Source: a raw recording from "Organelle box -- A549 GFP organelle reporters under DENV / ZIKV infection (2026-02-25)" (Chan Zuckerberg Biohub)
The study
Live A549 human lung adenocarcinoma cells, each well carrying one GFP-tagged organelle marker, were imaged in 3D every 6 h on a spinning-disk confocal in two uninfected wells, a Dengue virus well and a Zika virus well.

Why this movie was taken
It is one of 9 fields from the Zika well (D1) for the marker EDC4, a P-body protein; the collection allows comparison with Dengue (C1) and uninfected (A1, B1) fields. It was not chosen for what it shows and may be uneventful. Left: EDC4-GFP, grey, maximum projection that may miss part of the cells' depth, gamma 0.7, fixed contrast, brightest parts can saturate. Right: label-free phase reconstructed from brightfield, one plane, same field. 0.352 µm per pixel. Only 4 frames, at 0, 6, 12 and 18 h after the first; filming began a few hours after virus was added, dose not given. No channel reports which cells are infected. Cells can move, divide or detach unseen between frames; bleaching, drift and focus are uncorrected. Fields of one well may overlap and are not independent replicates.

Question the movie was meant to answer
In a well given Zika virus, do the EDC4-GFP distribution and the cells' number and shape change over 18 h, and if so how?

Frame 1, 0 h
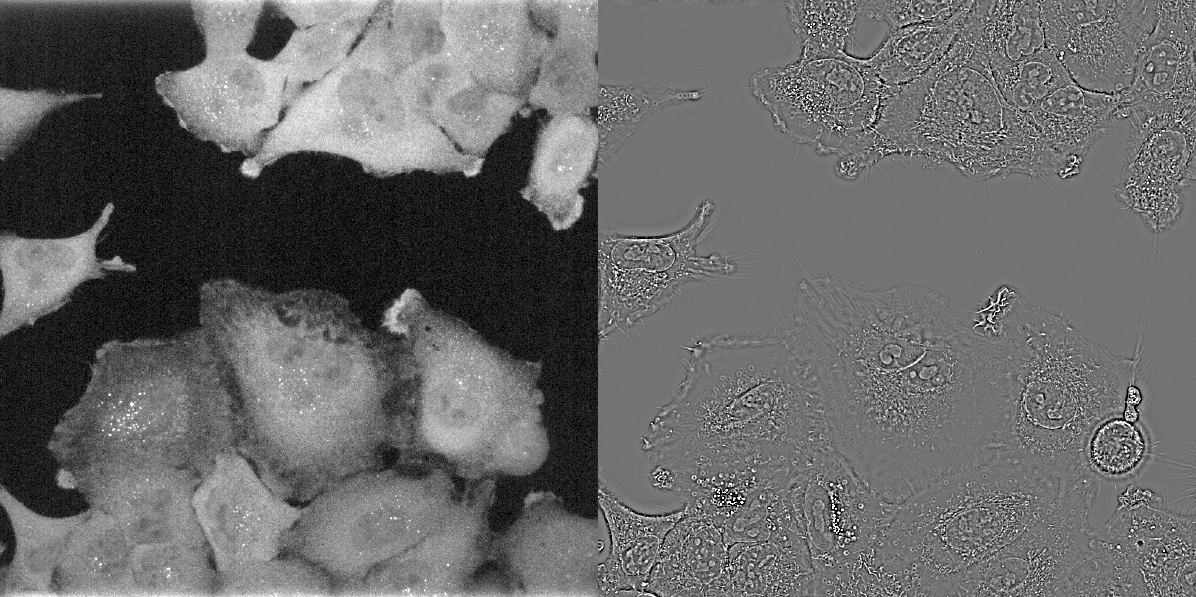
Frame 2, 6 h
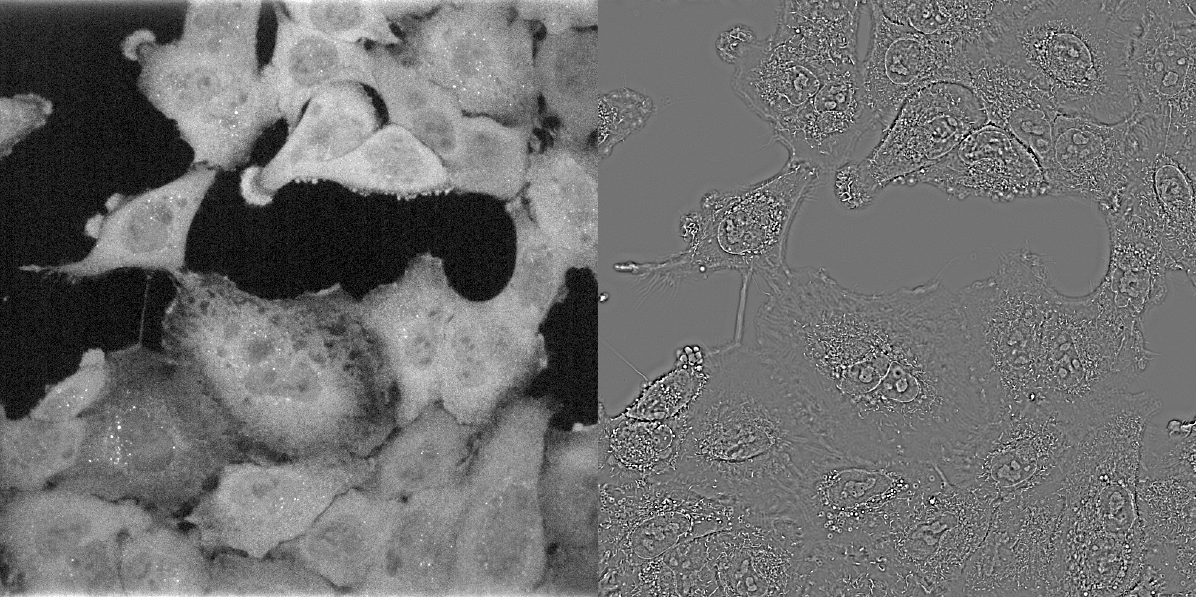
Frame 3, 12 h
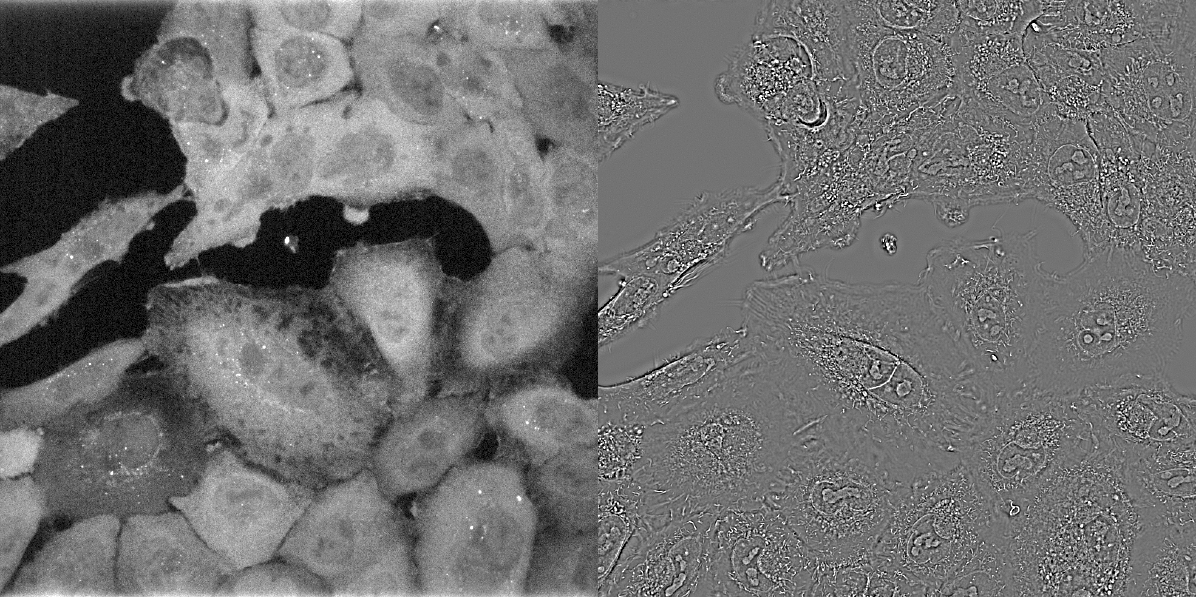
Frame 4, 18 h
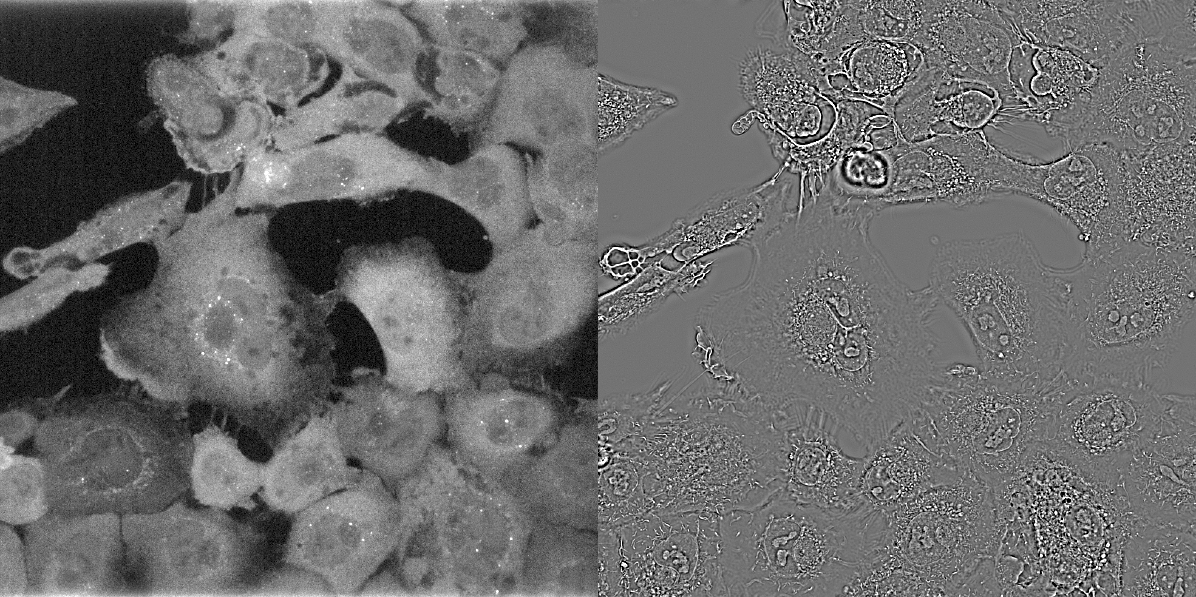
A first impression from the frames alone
EDC4 puncta come to ring a widening, granular, EDC4-poor zone beside the nuclei. Seen: the zone measured about 8, 11 and 13 µm across at 6, 12 and 18 h. Bright puncta move from scattered, to clustered near it, to an arc or ring at its edge. Phase shows granules and no nucleolus. Known: P-bodies contact ER and move along microtubules, and Zika packs perinuclear ER into a dense matrix. Inference: the cell may be building an organelle-packed or viral replication domain that excludes dispersed EDC4 and holds P-bodies at its border, which would be relocation rather than P-body loss. An enlarged Golgi or centrosomal region is the main non-viral alternative.

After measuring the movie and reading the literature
Growing EDC4-poor zone with dots at its edge
In one large two-nucleus cell from a Zika-treated well, a round patch beside the nuclei that is poor in a GFP-tagged RNA-granule protein doubled in area over 12 hours while bright dots gathered near its edge; this could be the known Zika-built compartment, but nothing in the movie shows that this cell was infected.

One cell, followed through four frames, carries this finding. The movie has no marker for infection, ER, Golgi, centrosome or DNA, so the cause cannot be tested here.

What is seen: beside the paired nuclei of a large cell in a Zika-treated well lies a rounded zone poor in EDC4-GFP. Its half-depth diameter is 8.0, 9.8 and 11.4 µm at 6, 12 and 18 h, and its area doubles at each of three thresholds (independent mask). It is darker than nucleoplasm sampled in the same frames. Phase shows fine texture and no nucleolus. Puncta within 6 µm outside the edge number 3, 5 and 12.

What speaks against the first account: puncta were already clustered at 0 h around a faint dim spot, total puncta went 13, 4, 11, 18, and the zone did not steadily deepen. Finding none inside means little at 6 and 12 h, when about one or fewer would be expected. The coarse granules surround the zone rather than fill it. Puncta also line ordinary nuclei in uninfected cells, so a border of puncta may arise around any body in the perinuclear area. I ran no test against that null. A maximum projection can make an apparent ring and cannot show contact; it would be unlikely to create a dim zone, but cell flattening could change its width.

Repeats: the full pattern appeared in 0 of 5 other movies. One ZIKV_2 cell has a similar zone without a ring. Five of 129 Zika candidates, from these two cells, and 0 of 75 Dengue and uninfected candidates qualified by eye, not blind. That is too few to call it Zika-specific.

The best reading, at about even odds, is the juxtanuclear Zika compartment seen in negative. Zika gathers ER into one spherical or toroidal mass beside the nucleus between 12 and 24 h, it grows in live cells, and it forms in A549. Both Zika fields show cytopathic change by 18 h. Against it, only one cell shows it clearly, where about 80% of infected A549 cells had asymmetric clusters at 24 hpi in one study; the infected fraction here is unknown. An enlarged Golgi or centrosomal region in a polyploid cell is the main rival.

No paper comes with the dataset. The compartment is known; what may be new is the EDC4 pattern, not found in my searches. NS3 or dsRNA, GM130, pericentrin, DCP1A and DNA staining in single planes would decide.

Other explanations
1. Enlarged pericentrosomal/Golgi region of a binucleate, probably polyploid cell (about 30%). For: position by the nuclei among granules; possible precursor at 0 h. Against: doubles in 12 h; no such zone in the few large or binucleate cells seen in the Dengue field and uninfected1_6, too few matched cells to exclude it.
2. Third nuclear lobe, micronucleus or engulfed body (about 10%). For: round and EDC4-dim. Against: darker than the sampled nucleoplasm at 6-18 h, no nucleolus or clear outline in phase. DNA not imaged; phase is one plane.
3. Early vacuole or other excluded volume (about 10%). For: vacuoles are common in this well by 18 h. Against: those are darker, smooth and sharply outlined.
Ring by geometry: compatible with all of these. Any body filling part of the perinuclear area may push puncta to its edge, and puncta also line nuclei in uninfected cells (uninfected1_6, tiles 127 and 129). No test against a perinuclear null was run and no calls remain, so specific edge attachment is not shown.
Projection: a maximum projection can hide or misplace puncta in depth and create an apparent ring; it fills in dim regions, so it would understate the zone rather than create it, but a change in cell thickness or shape, or in the depth covered, could alter its apparent width. Two-dimensional growth is therefore shown, volume growth is not. Six-hour gaps mean puncta were not tracked. Display scaling and bleaching do not explain a within-frame ratio.

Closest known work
Nearest: PMC8699624 (opened): Zika condenses ER into one toroidal or spherical viroplasm beside the nucleus, 23% of infected cells at 12 h and 79% at 24 h p.i., nucleus bean-shaped, centrosome and Golgi associated. Same place and timescale; SNB19 cells with ER and viral markers.
PMC10754076 (opened): perinuclear main replication compartments in live Zika-infected HeLa cells grow, merge and converge at about 16-28 hpi; ER marker.
PMC13288479 (opened): asymmetric Zika and West Nile vesicle clusters in an aggresome-like, vimentin-caged mass at the MTOC in A549; fixed staining.
PMC13517270 (opened): NS3 alone builds a similar structure.
PMC6613768 (opened): Zika alters stress-granule proteins; YB1, which can localise in P-bodies, is in replication complexes; cites Emara and Brinton 2007 on P-body assembly (not opened).
PMC11578589 (opened): IGF2BP2 in Zika replication organelles; DDX6 knockdown did not affect virus production.
These were read as passages, not in full; none returned showed P-bodies at the compartment. Left as possibly new: an EDC4-poor zone with EDC4 puncta at its edge, followed live in 1 cell. The compartment itself is known.

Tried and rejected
- Nucleus or lobe: unlikely, darker than sampled nucleoplasm at 6-18 h, no nucleolus.
- Vacuole: unlike the sharply outlined ones in ZIKV_2.
- Coarse granules filling the zone: not supported.
- Lower-left neighbour with a puncta ring at 12-18 h: could not tell in phase whether its oval is a nucleus; not counted.
- Dim-blob detector: 204 candidates in 24 frames (129 Zika, 5 Dengue, 70 uninfected), mostly nuclei, cell borders and vacuoles. It found the target in all three later frames, but its raw counts depend on cell density and were not used as a frequency.
- Not run, calls exhausted: perinuclear null test for edge puncta; blind per-cell scoring; more Zika and Dengue fields. Not possible here: z-planes and co-stains.
- Searches for P-bodies at flavivirus compartments returned nothing direct.

